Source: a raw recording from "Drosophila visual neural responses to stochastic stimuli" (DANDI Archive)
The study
The authors alter ion channel expression in single cell types of the fly's motion-detection circuit and image direction-selective T4 (light edges) and T5 (dark edges) cells, to ask how the timing of their inputs sets speed tuning. Mi1 is an excitatory input to T4.

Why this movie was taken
It is one of many recordings, and nobody chose it for what it shows. By its label it is a genetic control: Mi1 driver, no manipulation. A living female Drosophila's optic lobe is imaged by two-photon microscopy (930 nm); T4 and T5 express GCaMP6f (brighter when calcium rises). Left: fluorescence, fixed contrast. Right: dF/F against each pixel's 25th percentile in this clip, black -68.1% to white +494.1%. The session used visual stimuli including sine-wave gratings; what was shown in this clip, and when, is not stored. Raw frames 1-780 of 12762, 4 averaged per frame (about 0.31 s), 0 to 59.69 s at the stated 13 Hz (the series header says 3 Hz, taken as an error). Stored frames appear motion-corrected: black margins and jumps are possible (15 raw frames moved back). 1 px smoothing; bleaching uncorrected; horizontal stripes or uniform flicker are probably stray stimulus light. Scale not recorded; view may be rotated or mirrored.

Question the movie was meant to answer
Does calcium in T4 and T5 change during the clip, and if so where and when?

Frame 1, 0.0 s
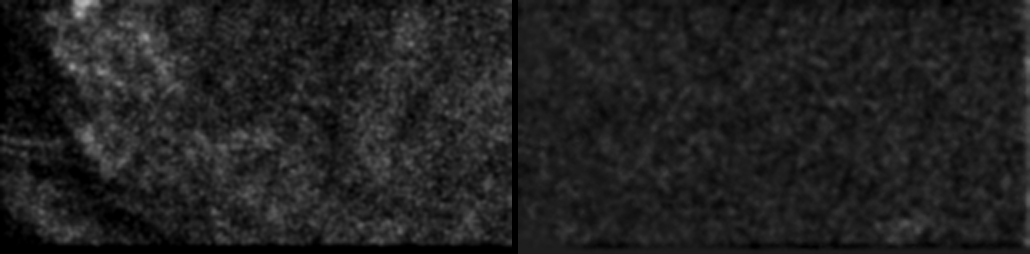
T4 and T5 cells are the fly's first neurons that respond selectively to the direction of motion. From other work, T4 dendrites in the innermost medulla combine excitation from Mi1 and Tm3 with differently timed inputs such as Mi9, Mi4 and C3, so light edges moving one way drive them best. T5 does the equivalent for dark edges in the first lobula layer, fed by Tm cells. Both send axons to the lobula plate, where four layers each represent one direction. Changing channels in an input such as Mi1 should alter the filtering that sets speed tuning; this control fly has the Mi1 driver but no manipulation, so it shows the normal circuit.

At this moment the T4 and T5 processes are close to rest. GCaMP6f gives only a dim, grainy signal, strongest in a band of neuropil beside a dark gap and weaker in a broad field farther across, and dF/F is nearly uniform around baseline. One slightly raised patch at the field's lower margin could be a few weakly active terminals, but noise is as likely. The bands are probably separate T4/T5 arbor zones, yet I cannot tell medulla, lobula and lobula plate apart here. Coherent rises across neighbouring processes would mark a visual response.

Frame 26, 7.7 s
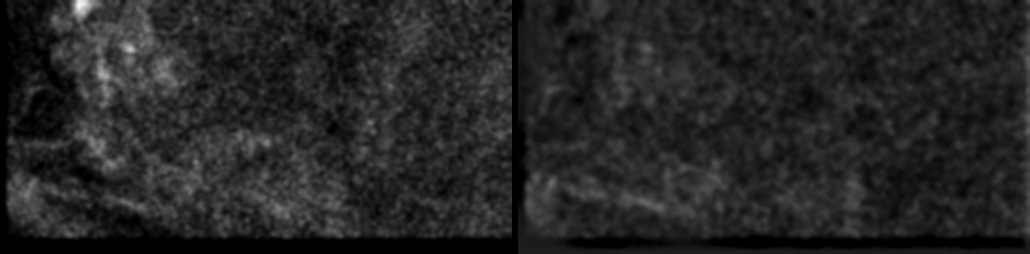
T4/T5 processes in the broad field had a weak but widespread calcium rise at the start, followed by more local activity nearer the gap. The lower-margin patch suspected at 0 s brightened at 0.3 s, then much of the far field rose together, to about 30–45% above baseline at 0.6–0.9 s, and most of it was fading by 1.5 s. Wide recruitment that fades within about a second fits a brief common drive, such as a stimulus appearing, but the stimulus is unknown.

In the band beside the gap, a compact spot, perhaps a terminal or a short stretch of neurite, was already bright at 1.5 s, stayed so to 2.5 s and was dim by 2.8 s. A broken ring of deeper processes rose at 3.1–3.4 s, and an elongated process near the spot was active from about 4.0 to 5.2 s. Such isolated rises could reflect local input to a few columns or spontaneous fluctuation. The widespread dF/F edges at 5.8–6.5 s are mostly misregistration as the brain moved. The thin fibre and the neuropil across the gap are raised now, through calcium, focus or both.

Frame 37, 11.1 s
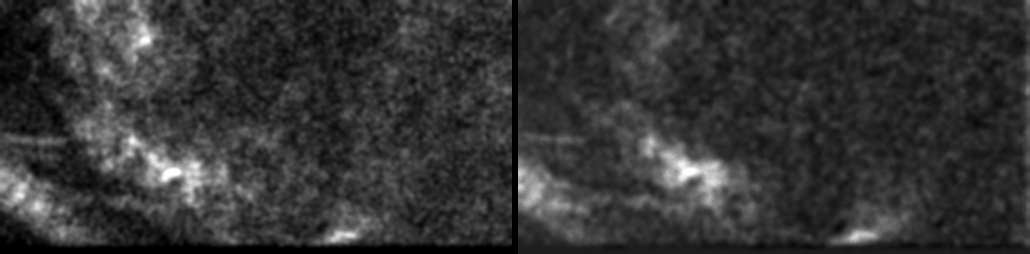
T4 and T5 processes now show the clip's first strong, coordinated calcium rises, first largely in place and then travelling. From 8.0 s a narrow strip across the broad field rose, brightest at its lower end at 8.6–8.9 s, and it largely faded in place by 9.8 s; a cluster in the upper part of the band beside the gap peaked near 8.9 s. A second response then began next to the gap. Clumped arbors by the entering fibres rose together with the fibres at 10.2–10.5 s, activity extended along the band by 10.8 s, and at 11.1 s a much stronger patch farther along is active while the first dims. Neuropil across the gap and a patch at the field's lower margin rise too.

Because these arbors are known to be retinotopic, the sequence from 10.2 s probably reflects an edge or bar sweeping the visual field and driving successive columns, though without stimulus timing this is a guess. The earlier strip hardly moved and may answer a different stimulus. Small brain movements poorly explain the ordered rise and fall.

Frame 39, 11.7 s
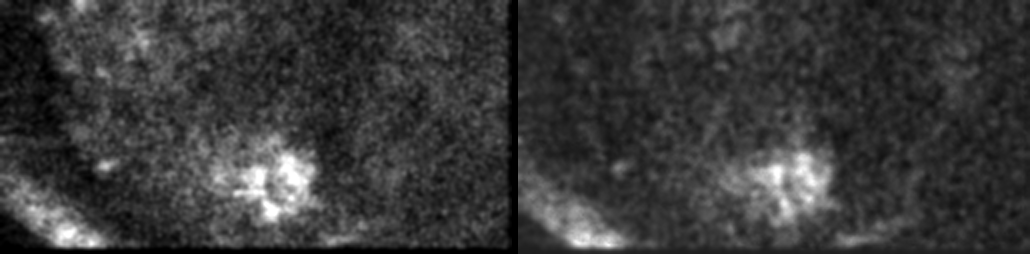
The T4/T5 response keeps travelling: calcium falls in the processes that were active at 11.1 s while neighbours deeper in the neuropil rise. By 11.4 s the strong patch had spread away from the gap into a broader arc, and by 11.7 s it is a clumped cluster farther along, with the original site near baseline. Decay within a few tenths of a second fits GCaMP6f after brief drive, so each group of processes is probably excited only briefly.

In the neuropil across the gap, the brightest activity also moved along the band, peaking at 11.4 s and easing by 11.7 s. Two arbor zones active together could be different compartments of T4/T5 cells viewing the same part of visual space, but that is a guess. The lower-margin patch faded almost in place, so a rigid brain shift cannot explain the travelling cluster. The entering fibres dimmed along with the arbors beside them, as expected if both belong to cells whose calcium is falling, although a small focus change is not excluded. The sequence strengthens the moving-edge interpretation.

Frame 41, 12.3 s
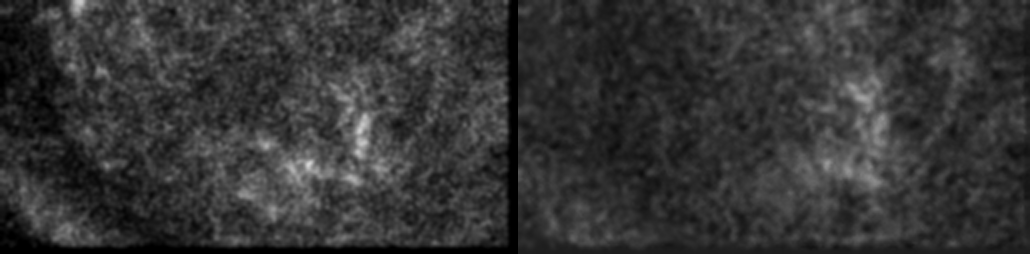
The T4/T5 activity keeps travelling away from the gap but weakens, as if the drive is passing on or leaving the columns in this plane. The cluster bright at 11.7 s shrank by 12.0 s to a compact core on its far side, with small new spots beside it. By 12.3 s that core had largely faded, and a fainter, elongated strip of processes had risen still farther along. Its long axis lies roughly across the direction of travel, as expected if an edge excites a row of retinotopic columns together, though this remains a guess.

The neuropil across the gap dropped sharply by 12.0 s and is near baseline now, so the two zones no longer respond together. They may be sampling different columns, or the plane may miss the matching arbors. The weaker strip could reflect fewer or less strongly driven cells, but slight brain movement may also have blurred or defocused it.

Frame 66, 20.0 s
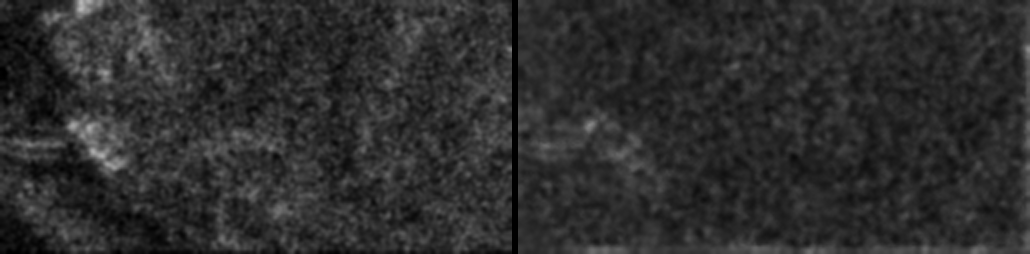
The travelling T4/T5 response reaches the far side of the neuropil and ends, and activity then seems confined to the entry zone beside the gap. By 12.6 s an oblique band at the far margin had begun to rise as the strip faded; it became fine parallel processes, peaked at 14.2–14.5 s at about twice its baseline and was largely gone by 15.4 s, consistent with a sweep leaving the sampled columns.

From 14.8 s the entering fibres and the neuropil edge next to them brightened, with compact spots, perhaps terminals or neurite swellings, strongest from 16.3 to 18.8 s with a dip near 17.5 s, and much weaker at 20.0 s. Unlike the brief travelling clusters, this signal stayed in place for about 5 s. Fibres and arbors rose and dipped together while resting landmarks elsewhere kept their pattern, so prolonged calcium in neurites and arbors of the same cells is more likely than a focus change. A faint rise of similar absolute size over tissue and dark gap alike is probably stimulus light. The rest of the field shows no separate local response.

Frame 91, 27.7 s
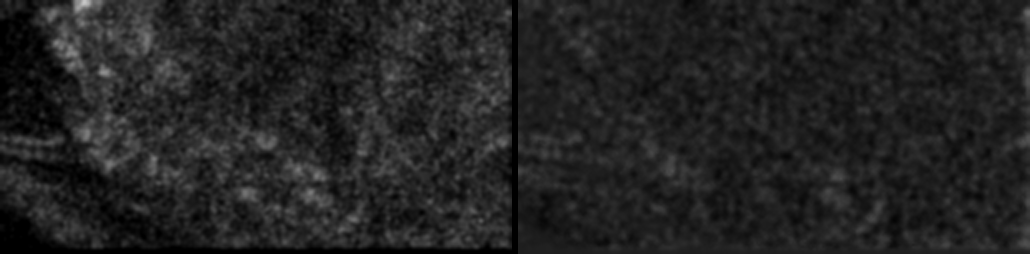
T4 and T5 processes produce a second brief, travelling calcium response, again starting beside the gap and moving away from it. The sustained entry-zone signal had faded by 20.6 s and returned briefly at 21.2–21.8 s, in arbors and fibres together. The crossing began at 22.8–23.1 s, when the entry-zone arbors rose again with a spot near the lower margin. By 23.7 s an intense clump and fine branches in the lower neuropil were active, by 24.3 s a branched arbor beyond them, and by 24.6 s a short bright strip still farther out, with a patch above it at 24.9 s. Only weak patches remained at 25.2 s, then a faint oblique strip, and now only faint spots.

This repeated direction, and a crossing that again takes a few seconds, strengthens the idea that a moving edge or bar excites successive retinotopic columns, although the stimulus is unknown.

The neuropil across the gap stays near baseline throughout, unlike at 11.4 s. The two crossings therefore do not drive that arbor zone equally, perhaps because they differ in contrast polarity, or in the part of the visual field they reach.

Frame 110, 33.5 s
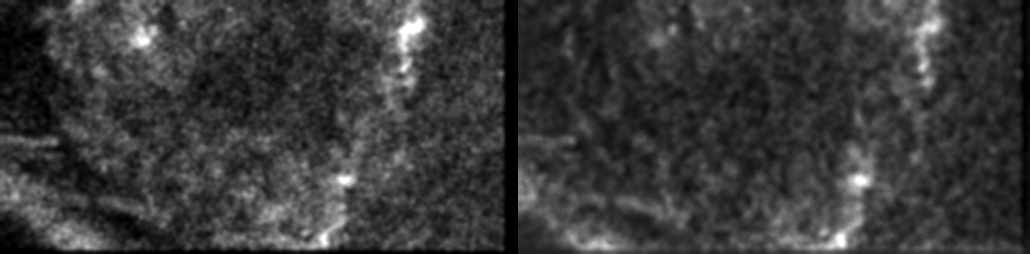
T4 and T5 processes produce two separate responses here, the second among the strongest so far. After a weak rise at 28.0 s, the entering fibres and the clumped arbors beside them brighten together at 28.6–28.9 s, then both fade by 29.5 s. Their matched time course favours shared calcium in neurites and arbors of the same cells, although focus cannot be excluded.

After a quiet period, oblique processes in the far field rise from 32.3 s, with a lower-margin patch strongest at 32.6–32.9 s. By 33.5 s those have dimmed, and a narrow, broken strip with intense spots, visible from 33.2 s, is active nearer the gap. If these belong to one sweep, activity is now travelling toward the gap, opposite to the previous two crossings, as a reversed stimulus direction might cause by recruiting other T4/T5 subtypes. That is a guess.

The neuropil across the gap rises over the same second, to about twice its baseline, and an isolated upper spot is raised as well. A rise this large that follows the field's onset is probably partly calcium, though the brain shifted and a new fibre appeared.

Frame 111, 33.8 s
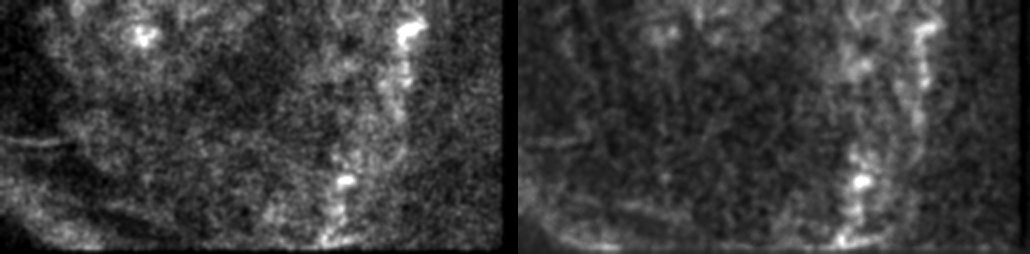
The T4/T5 response is still building along the strip, and more of its processes are now active together. In the lower segment, new spots fill the space between the two that were bright at 33.5 s, while the upper segment extends weakly toward it. This fits a row of neighbouring retinotopic columns being excited nearly together by one extended edge, though that remains a guess without stimulus timing.

A fainter patch has also risen on the gap side of the upper segment. It is in the direction expected if activity is travelling toward the gap, but the original strip has not yet faded, so calcium is spreading more clearly than it is moving. GCaMP6f's slow decay could keep recently driven processes bright as new ones join. One frame cannot settle the direction.

The isolated upper spot stays raised, while the neuropil across the gap dims slightly. The entering fibre has shifted a little, so small focus changes may contribute, but they poorly explain new spots appearing beside steady ones.

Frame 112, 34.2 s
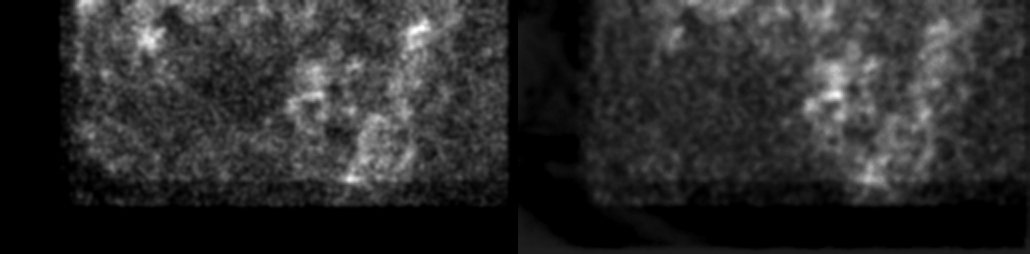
The T4/T5 activity now appears to be moving toward the gap rather than only spreading. A clumped, broken ring of processes has risen on the gap side of the strip, beyond the faint patch of 33.8 s, while the strip's intense spots have dimmed. This favours the reversed sweep suggested at 33.5 s, with the next retinotopic columns being excited as calcium falls in those just passed. T4/T5 subtypes tuned to the opposite direction may be responding, but stimulus timing is missing.

The handover is incomplete: the strip's lowest spot persists weakly, and diffuse processes between its two segments are raised, as slow GCaMP6f decay or a ragged front could produce.

The brain jumped strongly here, so a focus change could dim the strip and reveal other arbors. The isolated upper spot and the strip's landmarks stay nearly in place after correction, so sideways misregistration alone is a poor explanation. The entering fibre and neuropil across the gap have left the image, so their activity is unknown.

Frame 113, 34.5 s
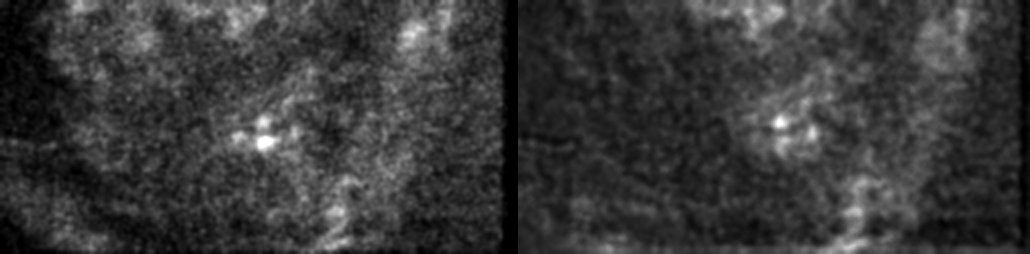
The T4/T5 response has moved another step toward the gap, which strengthens the case for a reversed sweep. The broken ring of processes active at 34.2 s has faded to faint oblique strands, and a compact group of spots has risen beyond it on the gap side, while the diffuse activity between the older strip's segments has mostly gone. Brief drive passing to the next retinotopic columns would explain this order. The spots may be terminals or neurite swellings. The brightest rises no more in dF/F than its neighbours, so it is probably a process with high resting fluorescence rather than the most strongly driven one.

The brain has jumped back, so a focus change may sharpen the cluster, but higher landmarks moved much less than the activity did. Clumped processes near the lower margin are also raised, possibly the trailing end of the same front, although that margin was cut off before. The neuropil across the gap is visible again and only slightly raised, but the edge that contains it is still partly lost after the jump, which lowers its signal, so whether it shares this response cannot be judged here.

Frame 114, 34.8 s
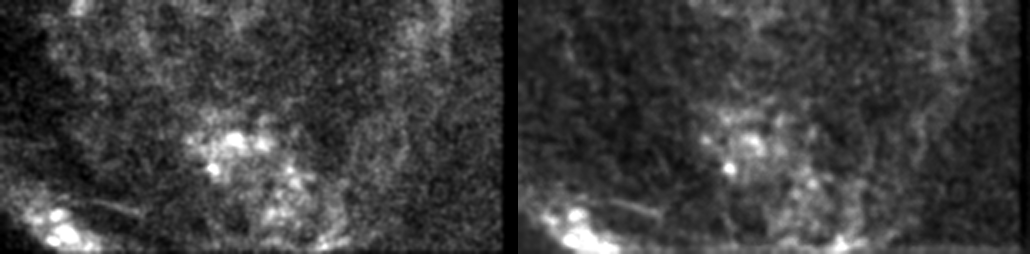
T4 and T5 processes nearer the gap are now active, and the response has widened from a compact group into a broken, oblique row of spots and short branches reaching toward the lower margin. The spots that led at 34.5 s have dimmed while new ones rise on their gap side, so calcium is again passing to neighbouring processes in the direction expected of the suggested reversed sweep. The row's length fits an extended edge driving many retinotopic columns together, although the stimulus remains unknown.

The neuropil across the gap is now strongly active, at nearly three times its baseline, with intense spots at its lower end. It was already about doubled at 33.5 s and could not be read at 34.2–34.5 s, so this is probably a second, stronger phase of activity in another T4/T5 arbor zone. The adjacent fibre came into view simultaneously, so movement or focus may contribute. The upper patches faded as activity spread lower down, which argues against uniform brightening but not against tilt of the imaged tissue.

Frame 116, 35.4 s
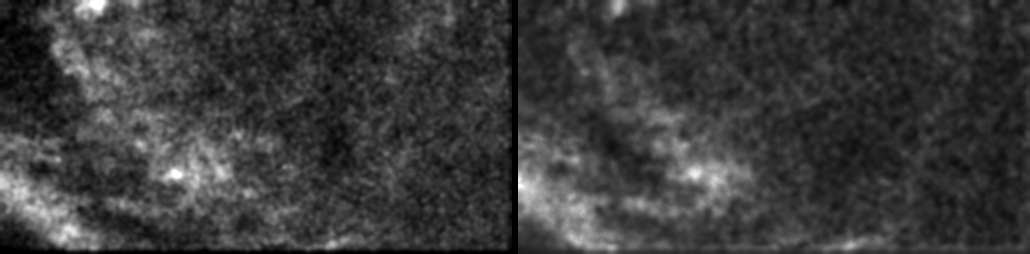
T4 and T5 activity has taken another step toward the gap, reaching the entry-side neuropil while weakening. By 35.1 s the strongest spots of the broken row had dimmed and a faint oblique strand had risen toward the gap. Now one compact spot and a diffuse patch are active still nearer the gap, with weakly raised processes trailing along the neuropil edge, and the far field is near baseline. From its rise at 32.3 s, this crossing has taken about 3 s, similar to the earlier opposite sweeps, so a reversed edge or bar at comparable speed is probable, though unproven.

Across the gap, activity peaked at 35.1 s and has moved along that band too, away from its lower end, opposite to its movement at 11.1–12.0 s. Both arbor zones have therefore reversed their order of activation together, as expected if each carries a map of the same visual space. Brain movement blurred the nearby fibre, so smearing may broaden the band, but it poorly explains an orderly reversal in two places. The bright upper spot shifted slightly the other way, so sideways movement does not explain the advance.

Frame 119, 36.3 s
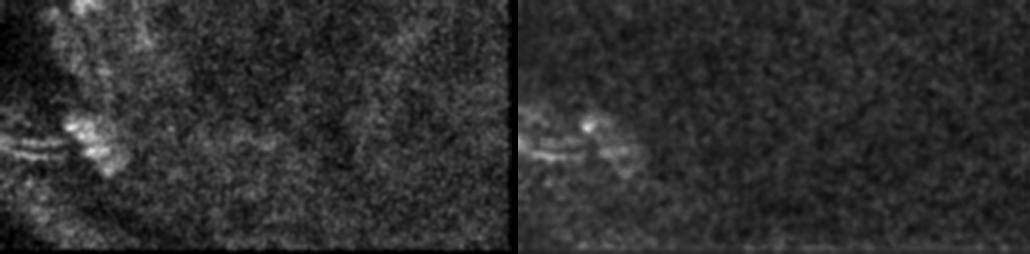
The travelling T4/T5 response has ended, leaving only the entry zone beside the gap clearly active. By 35.7 s the compact spot and diffuse patch of 35.4 s had weakened sharply, while processes higher along the neuropil edge were briefly active, and by 36.0 s the neuropil beyond the entry zone showed no local response. This fast decline fits drive leaving the sampled columns, with GCaMP6f following within a few tenths of a second. The neuropil across the gap faded over the same interval, so both arbor zones lost their activity together.

The clumped arbors where the fibres enter are rising, with one compact spot at the gap edge that has brightened steadily since 35.7 s. They could be the last columns reached by the sweep, but a similar signal outlasted the opposite sweep at 14.8–20.0 s, so it may be a separate response. The fibres brightened with the arbors, as they did before, which favours calcium shared within the same cells; a focus change is possible but not needed.

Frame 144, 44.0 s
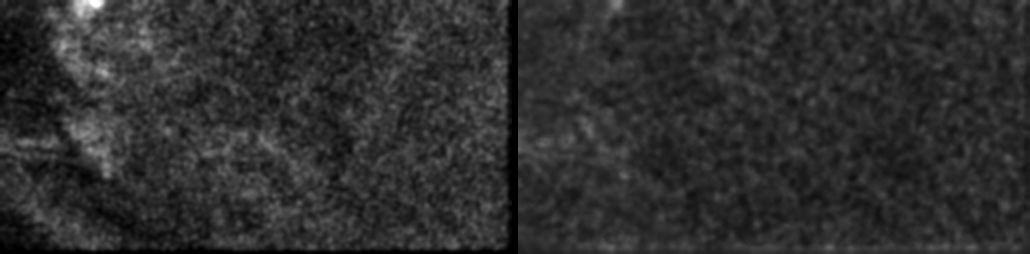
The T4/T5 processes in the entry zone stay active for several seconds and wind down slowly, while the rest of the field shows no local response. The compact spot at the gap edge and the clumped arbors beside the fibres peak at about 36.9–37.2 s, weaken unevenly from 37.8 s and are faint but still raised at 44.0 s. Because this signal stays in place for about 8 s, it is probably a separate, sustained response rather than the last columns of the sweep. A similar one followed the opposite crossing at 14.8–20.0 s, so it does not depend on one sweep direction. Prolonged input or slow calcium clearance in these neurites could maintain it, but the movie cannot distinguish them.

The fibres and arbors fade over a similar period, and resting landmarks elsewhere keep their pattern, which fits shared calcium better than a focus change. At 41.5 s, moreover, the spot is brighter than at 40.0 s while the fibres are dimmer. As after the 11 s sweep, a faint rise covers tissue and dark gap alike, probably stimulus light. A bright structure at the upper margin may simply have moved into view.

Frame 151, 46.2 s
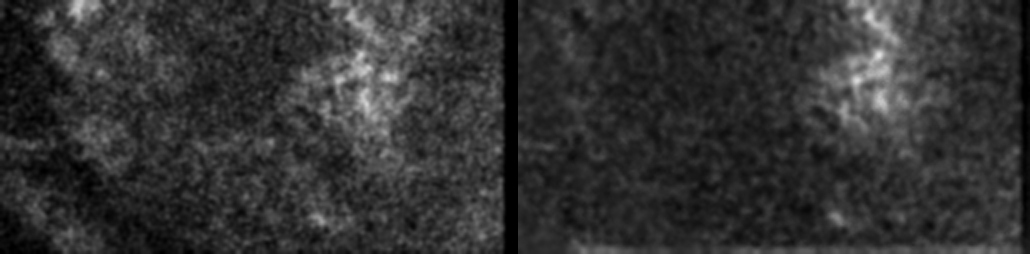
T4 and T5 processes in the far field begin a new strong calcium response after a quiet period. From 44.3 to 45.5 s the neuropil stays near baseline; by 45.8 s an intense oblique process and a ring of weaker patches have risen at the upper margin, far from the gap. Now the activity forms a broad cluster of branched processes reaching lower and toward the gap, and a separate spot has risen near the lower margin.

A rise from baseline within one frame fits sudden excitation of several neighbouring columns. This start in the far field resembles 32.6 s, so it may begin another sweep toward the gap, but so far activity has spread more than moved. The lower spot could belong to the same extended edge.

The entry zone and its fibre stay dim and nearly in place, so brain shift alone is a poor explanation. The bright upper-margin structure kept high fluorescence while its dF/F fell, supporting resting brightness moved into view at 44.0 s.

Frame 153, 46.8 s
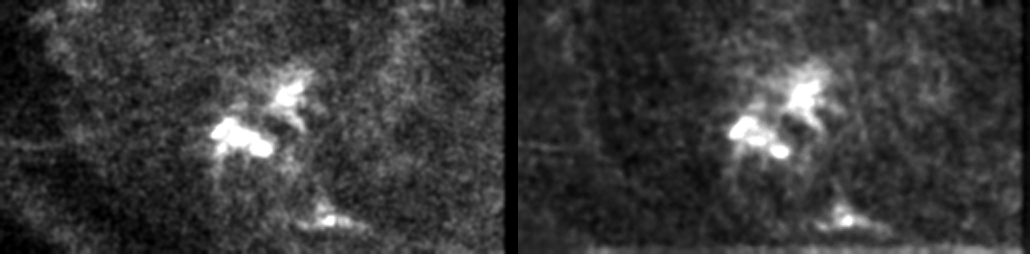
T4/T5 activity is now clearly travelling toward the gap, more strongly and compactly than when it began. By 46.5 s the broad cluster of 46.2 s had mostly faded and an intense, pronged clump had risen on its gap side. Now that clump is smaller but still bright, while a second row of intense, fused spots is active nearer the gap. This order strengthens the idea of a sweep like the one starting at 32.6 s, with successive retinotopic columns excited by a moving edge or bar; overlap between clumps fits GCaMP6f's slow decay. The clumps exceed the display ceiling, so their peaks cannot be compared, but dF/F confirms large calcium rises rather than high resting brightness.

The spot near the lower margin has become a small branched arbor that stays in place while the main activity moves. That weakens my suggestion of one straight edge; it may be a separately driven or slower-decaying process. The entry fibre barely moved and the neuropil across the gap stays dim, so brain shift explains little.

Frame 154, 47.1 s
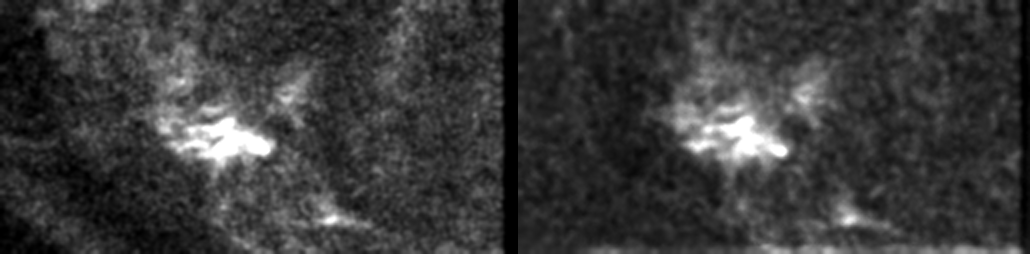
T4 and T5 activity takes another step toward the gap, and the leading group now recruits more processes. The far-side clump of 46.8 s has dropped to a weak remnant within about 0.3 s, while the row of fused spots has grown into a broader, branched cluster with fingers reaching toward the gap. A faint, diffuse rise lies beyond them and higher along the neuropil edge, perhaps the next columns starting to respond. Loss behind and gain ahead supports brief drive passing through retinotopic columns, as in the 32.6 s crossing, though the stimulus is unknown.

The cluster's trailing spot stays bright in place, so calcium outlasts the front there, through slow GCaMP6f decay or continued input. The small arbor near the lower margin also persists, slightly dimmer, which still suggests separate drive or slower decay. Both staying put argues against sideways shift. The entering fibre dimmed, so focus may have changed a little; the neuropil across the gap shows no clear response.

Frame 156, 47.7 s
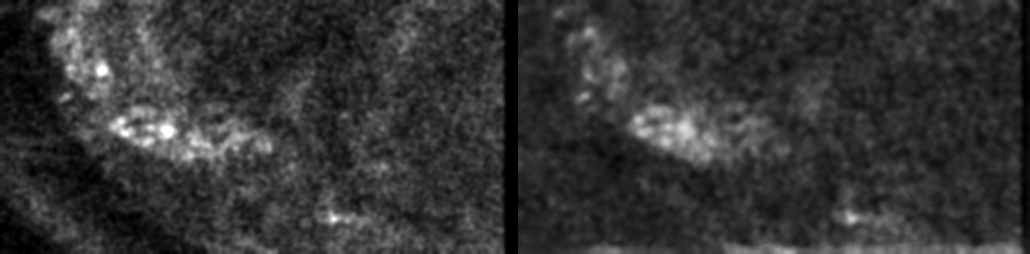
The T4/T5 response has reached the neuropil edge beside the gap and is losing strength. By 47.4 s activity had extended toward the gap as a string of spots and short loops, while the upper far-side remnant faded. Now this cluster is much dimmer overall, most strongly on its trailing side, and a separate group of spots has risen higher along the edge. That order again fits brief drive passing to the last retinotopic columns in this plane, roughly 2 s after onset at 45.8 s. The new group may be columns along the same front reached slightly later, but the stimulus is unknown. Its brightest spot is unremarkable in dF/F, so it probably has high resting fluorescence.

The trailing spot that stayed bright at 47.1 s had weakened by 47.4 s, which favours slow GCaMP6f decay over continued input there. The small arbor near the lower margin persists in place, dimmer, so sideways shift does not explain the advance, though focus could contribute to the general dimming. The neuropil across the gap still shows no clear response.

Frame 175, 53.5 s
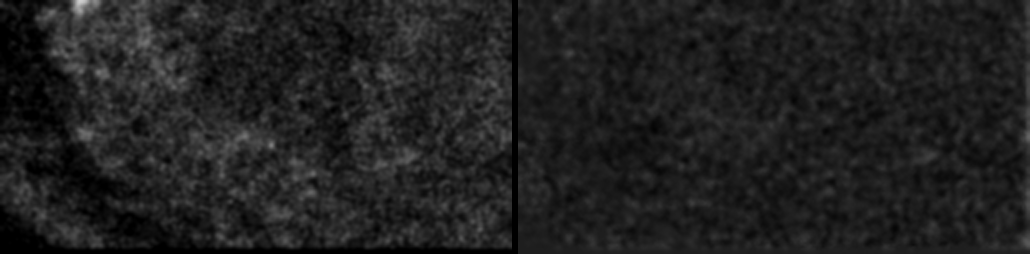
The T4/T5 sweep has ended, and a weaker, more local response has come and gone after it. By 48.6 s calcium was near baseline in the edge spots and the small lower-margin arbor, matching the fast decline after earlier sweeps. A compact patch remained on the old cluster's trailing side; it grew into a branched arbor by 49.5 s, weakened at 50.5 s and was gone by 51.7 s. Growth after the main decline argues against slow GCaMP6f decay alone and suggests fresh input to a few columns. Unlike the sustained signals after the two earlier sweeps, it lay deeper than the entry zone and was shorter, so that aftermath does not follow every crossing.

Faint strands farther from the gap at 50.5–51.7 s could mark a weak outward sweep, but brain movement is as likely. T4/T5 activity is now near baseline. The bright upper-margin structure has reappeared without a matching dF/F rise, so it again reflects resting fluorescence moving into view.

